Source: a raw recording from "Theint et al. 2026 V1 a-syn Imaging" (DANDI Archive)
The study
Lewy body dementias involve alpha-synuclein aggregates in cortical neurons and impaired visual perception. The authors inject primary visual cortex (V1) of Thy1-jRGECO1a mice with alpha-synuclein pre-formed fibrils, which seed aggregates, or a control solution, then image the awake mice through a cranial window over the following months.

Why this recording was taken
It is one of many sessions of spontaneous or grating-evoked activity, and was not chosen for what it shows. Mouse 307, awake and head-fixed before a black screen, 5 months after injection; the file does not say which injection. No stimulus is given. Two-photon imaging, upper layers of V1, 200 µm deep. jRGECO1a brightens when neurons and their processes fire; it does not report aggregates. Left: fluorescence, fixed contrast. Right: same field, dF/F against each pixel's 30th percentile in the clip, smoothed, dim pixels damped, black 0% to white +60%; faint flickering grain is photon noise. Excerpt of raw frames 2074-2673 of 3000 (10 per s), 4 averaged per frame: 150 frames 0.4 s apart, 0 to 59.6 s. Pixels 1.1 µm. Rigidly aligned; motion in depth remains, bleaching uncorrected. The picture may be rotated or mirrored.

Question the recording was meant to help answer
How does cortical alpha-synuclein pathology affect spontaneous activity of V1 neurons?

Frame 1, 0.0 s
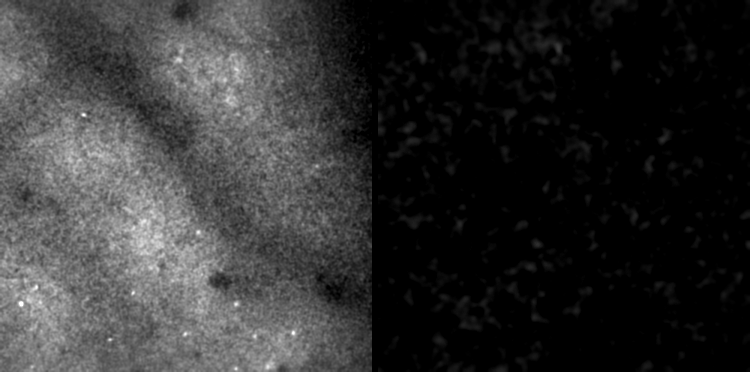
We are looking into the upper layers of primary visual cortex in an awake mouse, probably layer 2/3 at this depth. Thy1 drives jRGECO1a mainly in excitatory pyramidal neurons. When these cells spike, calcium enters through voltage-gated channels and the sensor brightens within tens of milliseconds, then fades over several hundred. Their dendrites and axons, with those of other labelled cells, form the neuropil, the diffuse glow filling most of the field; few cell bodies stand out from it. The dark diagonal band is probably the shadow of a surface vessel whose blood absorbs light, and the small dark patches may be vessels diving into cortex. The sharp bright specks could be sensor accumulated in lysosomes or autofluorescent lipofuscin; they cannot be read as alpha-synuclein.

Even without a stimulus, V1 is normally active, as recurrent and long-range inputs and arousal or movement drive sparse firing and shared surges. The experiment asks whether seeded aggregates, which can impair synapses and excitability, alter that activity. This mouse's injection is unknown, so its activity cannot be assigned to pathology.

At this moment the network is near its quiet baseline: dF/F shows only faint scattered grain, with no convincing active soma or neuropil surge. Sparse or weak firing could still go undetected.

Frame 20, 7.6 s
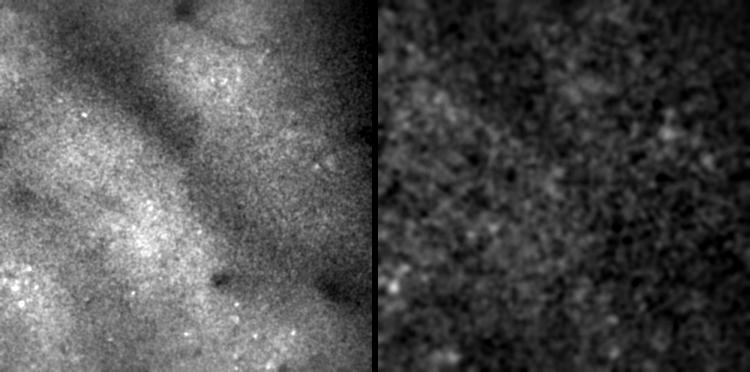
The network has left its quiet baseline: neurons fire in brief, scattered events over a shared background that rises and falls within a second. Neuropil dF/F is up by about 11% at 1.2 s, back at baseline at 2.4 s, raised from 3.2 s, lost for one frame at 4.4 s and raised again from 4.8 s to now. Such broad rises probably sum weak calcium signals in many dendrites and axons driven together, perhaps by arousal, though behaviour is not shown. The drop at 4.4 s is fast but plausible for this sensor, whose signal halves within 110-180 ms in V1 neurons of Thy1-jRGECO1a mice [PMC6181368].

Individual neurons stand out as soma-sized spots. At 1.6 s an upper-cluster neuron peaks after building for about 0.8 s, together with a cell below the central bright tissue; both are gone by 2.4 s. A cell just above the dark lower vessel fires at 3.2 s and again at 4.8 s. A right-side neuron fires at 3.6-4.0 s as a ring, the typical look of a cytoplasmic sensor around a dark nucleus. Weaker spots follow at 5.2 and 6.4 s, and a lower-left cell is active now. Different pyramidal cells thus take short turns.

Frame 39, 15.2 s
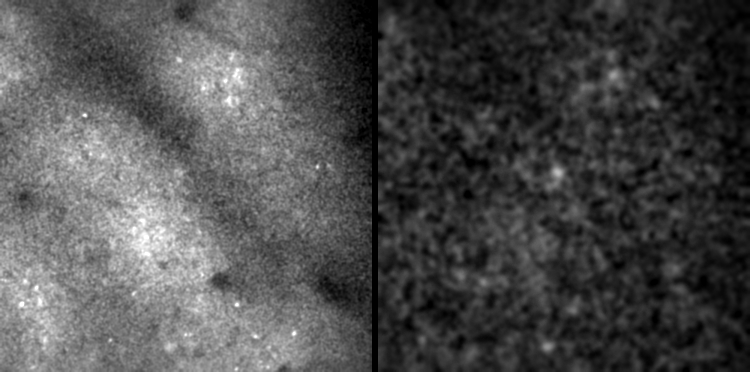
The shared drive to V1 slackens over several seconds and then returns, while single neurons keep firing. Neuropil dF/F stays about 9-12% up through 9.6 s and at 10.4 s, declines to about 2% by 12.4 s, dips below baseline for one frame at 13.2 s, and is raised again by about 14% from 14.4 s to now. The drive to these dendrites and axons therefore waxes and wanes over seconds, probably with brain state.

Several neurons fire as the shared signal wanes, so single-cell spiking does not need a broad surge. One at the left and a weaker one above the dark lower vessel light up at 10.0 s; both fade within about 0.8 s. The cell below the central bright tissue, active at 1.6 s, fires again at 12.0 s. The right-side ring-shaped neuron fires strongly at 12.8 s and has lost most of its signal one frame later, the pace expected of calcium decay after a short burst.

A cell beside the vessel shadow has been active since 14.8 s. The spot among the upper specks is weak and less certain.

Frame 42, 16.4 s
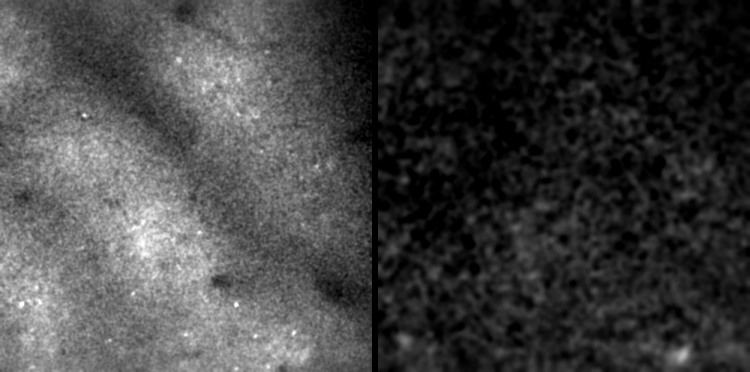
The shared drive to V1's dendrites and axons probably lapses for about a second here. Neuropil dF/F falls in one frame from about 14% above baseline to 4% below it, reaches 16% below at 16.0 s and is about 8% above now. Values under baseline do not require an artefact: the baseline is each pixel's 30th percentile, so it includes ordinary ongoing activity, and a real lull sinks beneath it. The pace also suits this mouse line's fast sensor kinetics. Tissue leaving focus is a weaker explanation, because the bright specks and vessels keep their places and the specks stay about as distinct as before, although a small shift cannot be excluded. Behaviour is not shown, so what ended the drive is unknown.

The cell beside the vessel shadow falls to about a third of its signal in one frame and is nearly gone by 16.0 s, a course that fits spiking that stops and calcium that clears. A neuron near the lower right edge brightens now while the shared signal is still modest, so its burst is probably selective.

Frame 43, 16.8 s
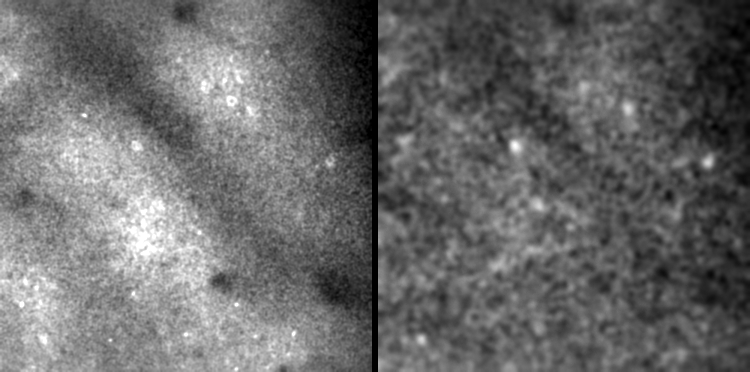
V1 enters its strongest shared surge so far, with several neurons firing on top of it. Neuropil dF/F jumps to about 31% above baseline across nearly the whole field within 0.4 s, as expected when many dendrites and axons are driven together, perhaps by arousal around a movement, though behaviour is not shown. The gain scales with local neuropil brightness, whereas the persistent specks do not brighten with it. That argues against a change in laser power or detection, and the unchanged specks and vessels against a large change of depth.

A neuron beside the vessel shadow and the right-side neuron, both showing cytoplasmic rings, give the strongest local signals, with a weaker one below the upper cluster. The cell at the shadow lies about 50 µm from the one active at 15.2 s, so it is another neuron; the right-side cell is the one that fired at 3.6 and 12.8 s. The clearest ring in the upper cluster, the neuron active at 1.6 s, barely exceeds its surroundings in dF/F, so it is probably bright because it holds much sensor. The lower-right neuron has fallen to about half its signal.

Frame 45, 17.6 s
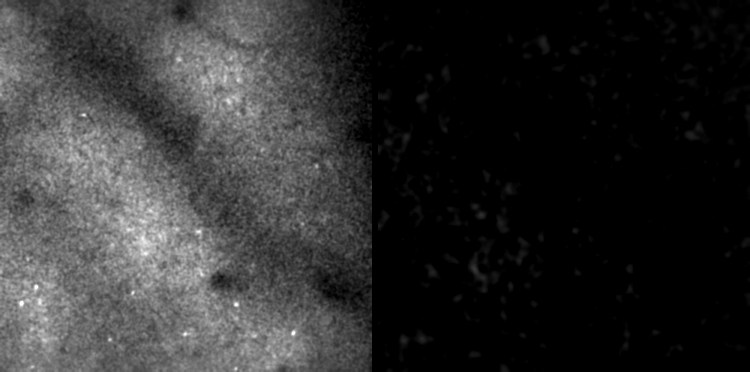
The surge lasts about 0.8 s and then ends as abruptly as it began, probably because the shared drive stops. Neuropil dF/F is still about 31% above baseline at 17.2 s and about 8% below it now, with roughly a tenth of the excess left after one frame. Calcium decay in this mouse line, halving in 110-180 ms [PMC6181368], would do much the same. Specks and vessels stay put, so loss of focus is not needed.

At 17.2 s more neurons join than a frame earlier. The bright spot beside the vessel shadow lies about one cell diameter from its place at 16.8 s and is stronger, so it is probably a neighbouring neuron firing. Others light up near the left edge and the lower edge. The right-side neuron falls from strong at 16.8 s to about half at 17.2 s and is nearly gone now, a decay over two frames that supports a real burst.

The staggered peaks suggest that a shared input recruits different pyramidal cells at slightly different moments.

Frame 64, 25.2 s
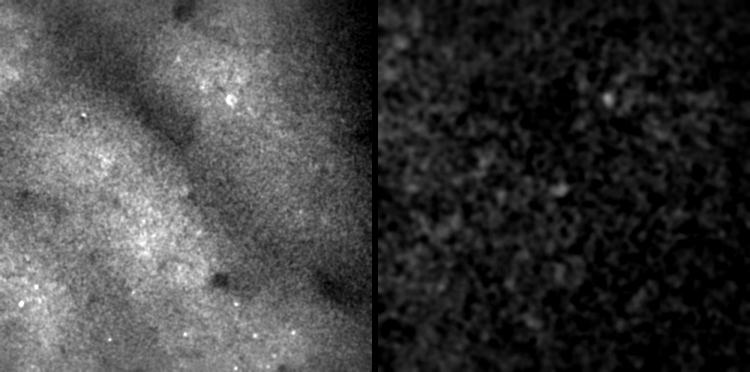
The network is quiet for about two seconds after the surge, then single neurons fire over a modest, fluctuating background. Neuropil dF/F is lowest at 18.8 s, about 10% up from 19.6 to 20.4 s, below baseline again at 20.8 s, and raised by 4-12% from 22.0 s to now. These swings probably follow shared drive to dendrites and axons.

Two cells on the flank of the vessel shadow fire together at 20.4 s, one of them at the site active at 15.2 s. A lower-left neuron stays bright from 22.0 to 23.2 s, too long for one brief burst given the sensor's fast decay, so it probably kept spiking. An upper-cluster neuron fires at 22.8 s and fades within one frame.

About two cell diameters away, the upper-cluster neuron active at 1.6 s lights up at 24.0 s, dims, and fires more strongly at 24.8 s. It now shows a clear cytoplasmic ring but weaker dF/F, consistent with calcium decay. Neighbouring pyramidal cells in one cluster are thus active at different times, which suggests selective input as well as shared drive.

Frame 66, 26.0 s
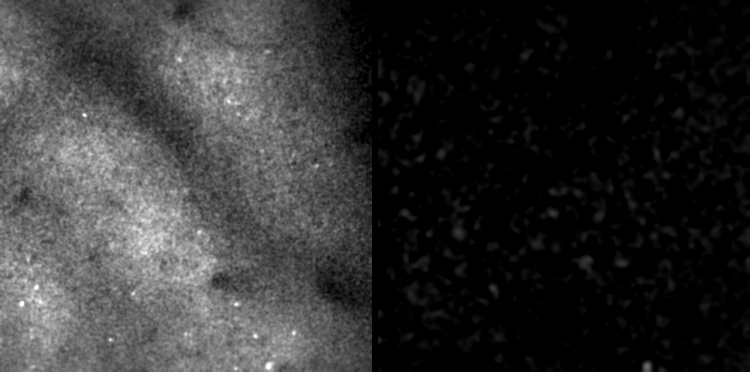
The shared drive weakens, but one neuron keeps firing through the loss. Neuropil dF/F is still about 7% above baseline at 25.6 s and about 4% below it now, a fall that calcium clearance from dendrites and axons can explain within one frame. The specks and vessels keep their places, so there is no sign that the tissue left focus.

The ring-shaped neuron of the upper cluster has lost most of its signal by 25.6 s. After its bursts at 24.0 and 24.8 s it dimmed over about 0.8 s, which fits spiking that tapers off followed by calcium decay.

A compact cell near the lower edge does the opposite: it appears at 25.6 s and stays nearly as bright now while its surroundings dim. Because the sensor would lose most of its signal in 0.4 s, this neuron probably continues to spike. It lies about 40 µm from the lower-right cell active at 16.4 s, so the two are different neurons. Firing against the trend of the neuropil suggests input that is selective for this cell.

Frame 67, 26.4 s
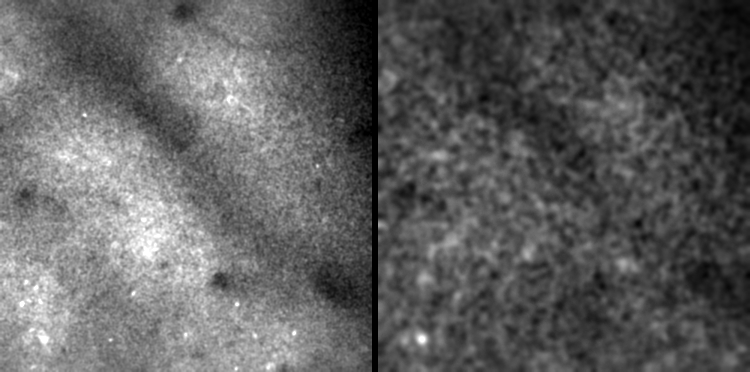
V1 probably receives another burst of shared drive, which raises calcium in dendrites and axons across the field. Neuropil dF/F jumps from about 4% below baseline to 25% above it within 0.4 s, a rise jRGECO1a can report, while persistent specks and vessels hold their places and brightness. It is smaller than the surge at 16.8 s and again could accompany arousal or movement, which are not recorded.

A lower-left neuron gives the strongest local signal. It is the same cell that stayed active from 22.0 to 23.2 s, so it has fired in two separate episodes, this time together with the network.

The lower-edge neuron falls to about half its signal as the neuropil rises. That is the course of calcium decay after its spiking ends, and it shows again that single cells and the shared signal can move in opposite directions. The ring-shaped upper-cluster neuron stands out only slightly, as expected for a sensor-rich cell that is not strongly active at this moment.

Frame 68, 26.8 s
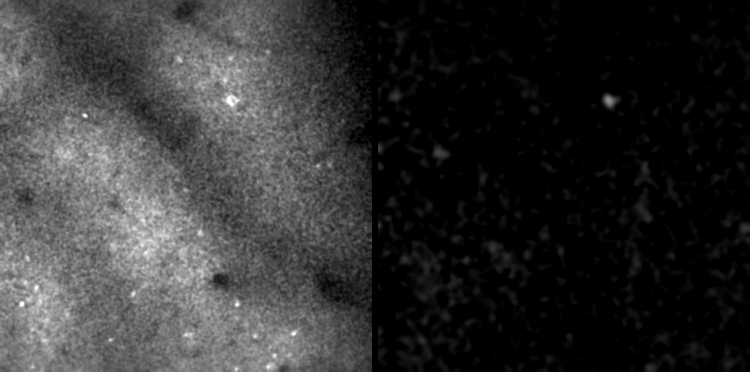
The shared burst ends within one frame while one neuron starts to fire. Neuropil dF/F falls from about 25% above baseline to about 4% below it, leaving roughly a quarter of the excess over the clip's floor, close to what the sensor's fast decay in this mouse line predicts for dendrites and axons. The lower-left neuron falls to about a third of its signal in the same step, as expected when its spiking stops too.

The upper-cluster neuron goes against this trend. Its cytoplasmic ring brightens and its local dF/F rises to about a third above baseline, the strongest in the field, while its surroundings dim. It is the same cell that fired at 1.6, 24.0 and 24.8 s, and the specks and vessels around it are unchanged, so calcium entry from another burst of spikes is the likely cause. A weak spot across the vessel shadow is mostly left over from the previous frame.

This cell's activity is therefore not simply set by the shared drive; local recurrent or selective inputs probably contribute.

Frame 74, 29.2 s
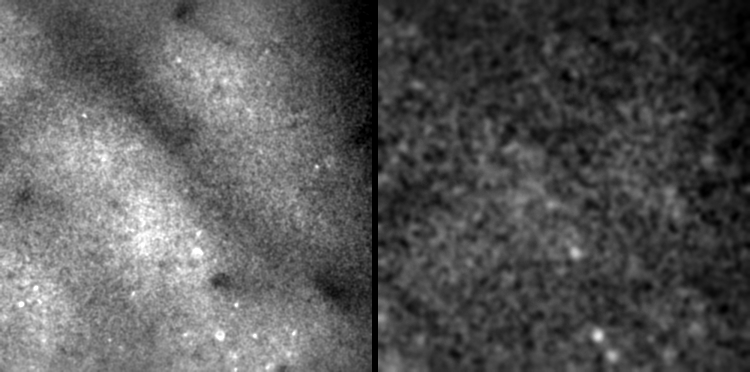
V1's shared drive is low for about 1.5 s and then returns sharply, while single neurons fire in the lull. Neuropil dF/F stays 4-7% below baseline until 28.4 s, is near baseline at 28.8 s and about 20% above it now, as dendrites and axons across the field are driven together again.

During the low, the upper-cluster neuron loses most of its signal by 27.2 s, the pace of calcium decay. The neuron just above the dark lower vessel, active at 3.2 and 4.8 s, fires at 27.6 s and fades by 28.4 s. The lower-edge cell seen at 25.6 s fires again at 28.0 s, with a shorter transient. Isolated spiking therefore continues when the neuropil is quiet.

Now the cell above the lower vessel lights up once more, together with two cells near the lower edge, one of them the strongest signal in the field. Because they fire in the same frame as the neuropil surge, a common input could have driven them.

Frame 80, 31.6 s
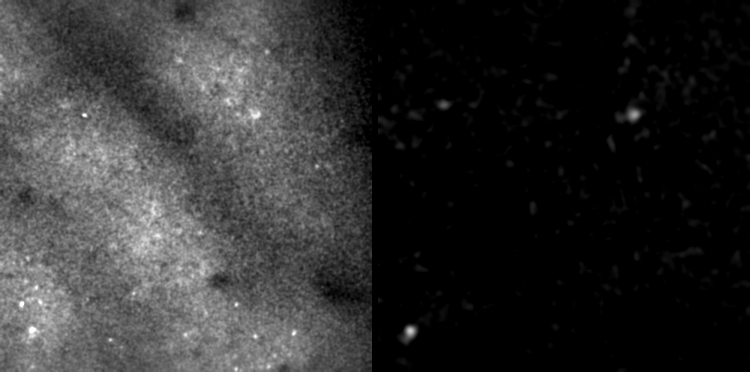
The shared drive falls away and stays modest while single neurons fire at different times. Neuropil dF/F drops to baseline by 29.6 s, and the cells beside the lower vessel and near the lower edge lose most of their signals in the same frame, as the sensor's fast decay allows. A small shared rise of about 9% at 30.8 s is over by 31.2 s, and the neuropil is about 7% below baseline now.

A lower-left neuron gives the most sustained firing so far. It brightens abruptly at 30.4 s and remains strong until now, dipping at 31.2 s, while the neuropil rises and falls around it. With a signal that halves in under 0.2 s in this line [PMC6181368], this probably means repeated spiking. A lower-edge neuron starts with it and lasts to 30.8 s, when several of its neighbours join.

Now a cell at the lower margin of the upper cluster fires strongly, with a weaker spot across the vessel shadow. It lies about 30 µm from the neuron active at 26.8 s, so another member of the cluster is active.

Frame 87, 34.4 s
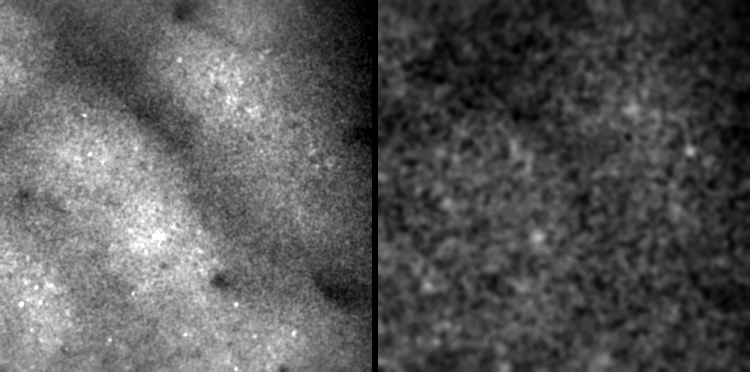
V1's shared drive comes and goes in two waves about two seconds apart. Neuropil dF/F is about 11% below baseline at 32.0 s, 16% above it at 32.4 s, fading at 32.8 s, low again at 33.2 s, and then climbs through 34.0 s to about 21% now. Each loss of signal is within reach of calcium decay in dendrites and axons, and specks and vessels do not change with the waves.

By 32.0 s the lower-left neuron and the cell at the margin of the upper cluster have about half their signal, and both are nearly gone one frame later, as expected once spiking stops. The joint loss therefore needs no change of focus.

Rings in the upper cluster at 32.4-32.8 s exceed their surroundings only slightly, so these cells are probably rich in sensor rather than firing strongly. Brief spots accompany the second wave: one left of the central bright tissue at 34.0 s, then a right-side cell and a lower-left cell now. These are probably different pyramidal neurons recruited one after another, although the weaker ones are close to the noise.

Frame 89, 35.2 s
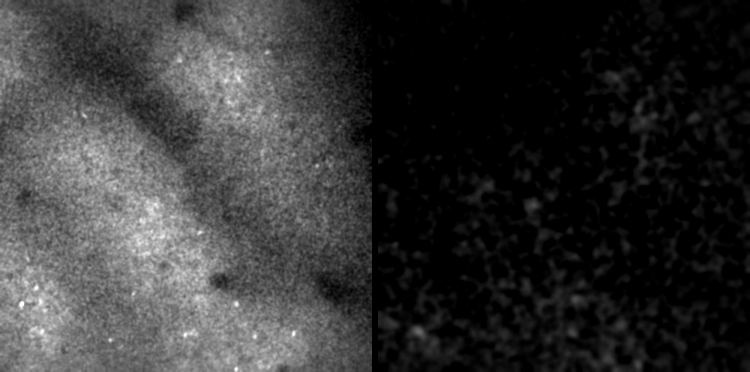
The shared drive wanes over about 0.8 s, unevenly across the field. Neuropil dF/F falls from about 21% above baseline to 4% at 34.8 s and 2% below it now, which fits calcium decay in dendrites and axons with a little drive persisting through the first step. Toward the upper left the signal is about 8% below baseline, while it is about 1% above baseline in the lower half of the field. Specks and vessels stay in place, so this more probably reflects uneven local activity than tissue tilting through the focal plane, although a slight tilt cannot be ruled out.

A lower-left neuron holds its signal at 34.8 s while the neuropil dims, then loses most of it by now. With this fast sensor, an unchanged signal for 0.4 s implies further spikes, followed by a normal decay, so the cell probably fired slightly beyond the end of the shared wave. The spot within the central bright tissue is gone by 34.8 s, but it was too weak to count as firs-class evidence of firing.

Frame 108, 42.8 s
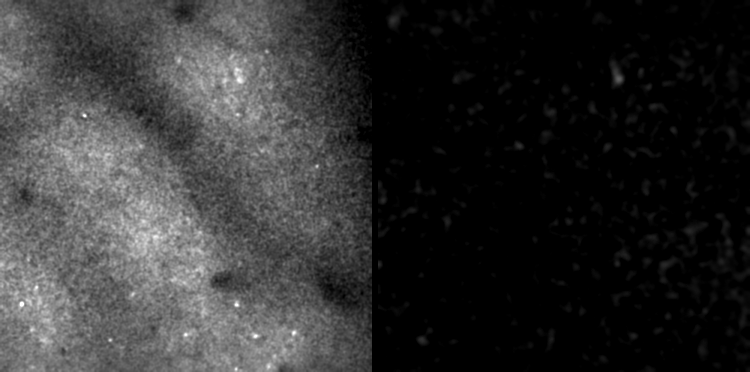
V1 is mostly quiet here, broken by two abrupt shared bursts and one slower wave. Neuropil dF/F stays within a few percent of baseline until 37.6 s, dips at 38.0 s, jumps by about 18% at 38.4 s and 20% at 39.2 s, each lost within one frame, then builds slowly from 40.8 s to 11% at 41.6 s and is low now. Single-frame bursts and slow builds probably reflect short and longer volleys of input to dendrites and axons. From 36.4 to 37.6 s the upper left is more active than the lower right, the reverse of 35.2 s, so the drive is not always uniform.

The clearest single-cell event is a lower-right neuron at 36.0 s, firing strongly while the neuropil is near baseline. A cell near the lower edge fires at 37.2 s. Several cells near the lower edge and right of the vessel shadow accompany the burst at 39.2 s, and the lower-edge neuron active at 29.2 s fires at 40.0 s. At 42.4 s and now an upper-cluster neuron, the one seen at 22.8 s, stays active as the neuropil fades. The right-side ring at 41.6 s is modest.

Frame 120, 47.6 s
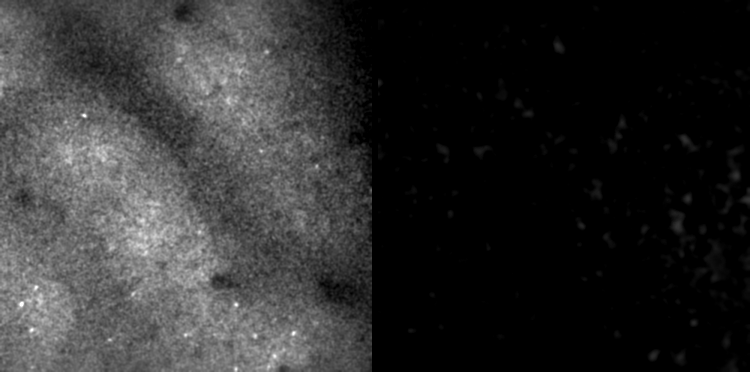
V1 shows only weak shared drive here, while upper-cluster neurons fire in turn. Neuropil dF/F rises by about 7% at 43.2 s and fades to 6% below baseline by 45.2 s, rises by 7% again at 46.0 s, and after a small rise at 47.2 s is about 9% below baseline now. These are modest swings compared with the bursts at 38.4 and 39.2 s.

The upper-cluster neuron that was active at 42.4 s continues to 43.6 s and then falls to about a quarter of its signal by 44.0 s. Four frames of steady signal from a fast-decaying sensor probably mean sustained spiking, followed by ordinary calcium decay. At 46.0-46.4 s the active spot lies about one cell diameter away, so a neighbouring neuron is probably firing. Its signal outlasts the peak of the neuropil by one frame and has faded by 46.8 s.

During the low at 45.6 s, one cell near the upper edge and one just above the dark lower vessel stand out briefly, again showing isolated spiking without much shared drive. The spot at 44.4 s is too weak to count.

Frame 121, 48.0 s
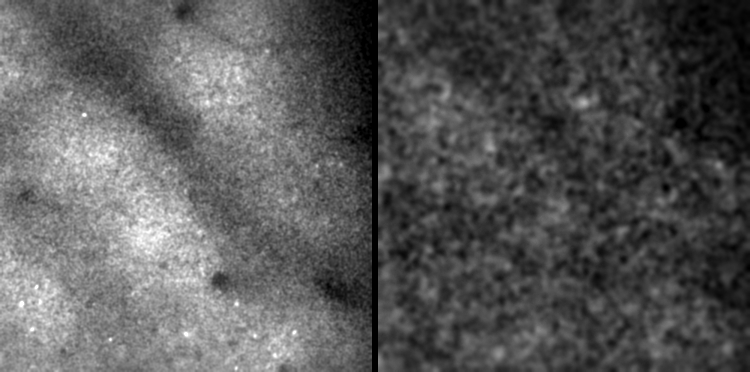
V1 is driven together again after the low. Neuropil dF/F climbs from about 9% below baseline to 21% above it within 0.4 s, with gains in every part of the field, somewhat larger toward the upper left than toward the upper right. A step this fast is within reach of jRGECO1a reporting a volley of input to dendrites and axons, and it resembles the bursts at 26.4, 29.2, 38.4 and 39.2 s. The persistent specks keep their places and the fine upper vessel its contrast, so a change of depth is a weaker explanation, though a slight shift could add to it. Arousal or movement might set such bursts off, but neither is recorded.

Single cells add little. A spot at the edge of the upper cluster, on the right flank of the vessel shadow, and one in the dim tissue at the right edge stand out most, so these neurons could be firing with the burst; the partial ring on the left flank barely exceeds its surroundings. The burst thus appears mainly in fine processes, as expected if much of it is synaptic input and local axonal activity.

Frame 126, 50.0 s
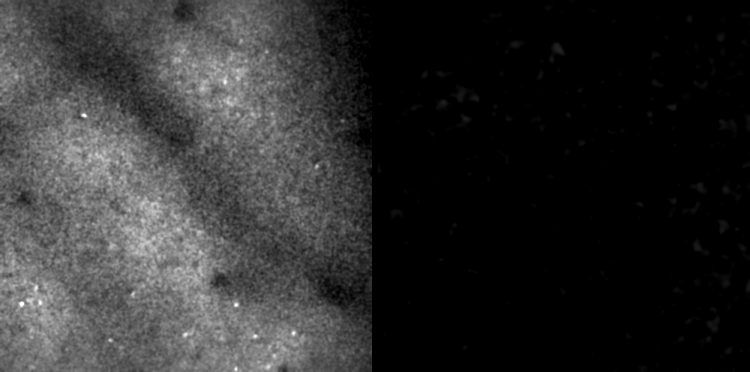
A lower-edge neuron fires a clear burst while the shared signal follows its own course. It appears at 48.4 s, peaks at 48.8 s at nearly half above its baseline and fades through 49.2 and 49.6 s, the build-up and decay expected of a short train of spikes. It is the same cell that fired at 29.2 and 40.0 s, and the specks around it persist, so refocusing is unlikely.

Neuropil dF/F drops to about 2% above baseline at 48.4 s as the burst at 48.0 s ends, recovers to about 11% at 49.2 s, and is about 10% below baseline now. The recovery is regional: toward the upper left it reaches about 20%, on the left flank of the vessel shadow slightly more, while the lower right gains only about 6%. That patch stays the most active for over a second, so a local group of dendrites and axons is probably driven more strongly than the rest. Its final loss, over 0.8 s, fits calcium decay as that drive ends.

The weak cells seen at 48.0 s have largely faded by 48.4 s.

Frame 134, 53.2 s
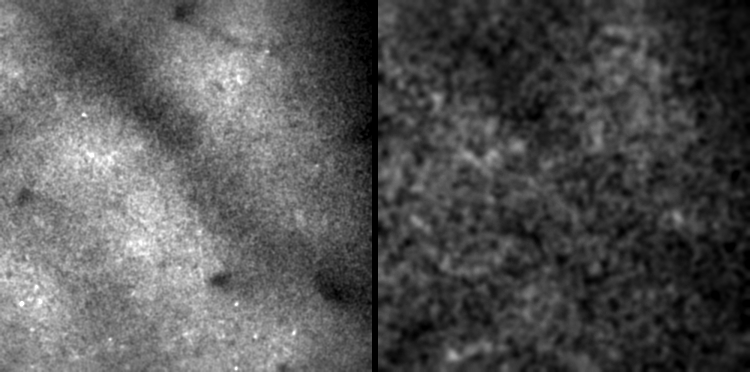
V1 passes through a slow shared wave and starts another, with a few neurons firing alongside. Neuropil dF/F is near baseline at 50.4-50.8 s, rises by about 15% at 51.2 s, declines steadily to 2% at 52.4 s and climbs to about 19% now. The decline lasts longer than the sensor's own decay, so the drive to dendrites and axons probably tapers off gradually here instead of stopping at once.

The clearest single-cell event comes before the wave: the lower-left neuron that fired through 30.4-31.6 s lights up at 50.8 s, when the neuropil is quiet, and has halved by 51.2 s. The cell just above the dark lower vessel builds from 50.4 to 51.6 s and has lost most of its signal by 52.0 s, a normal pace for this fast sensor. A cell beside the vessel shadow below the upper cluster is active at 52.0 s and weakens slowly through 52.8 s, which suggests a few further spikes.

The present rise is spread over many small spots on the left flank and near the lower edge, none of them strong, so it is carried mainly by fine processes.

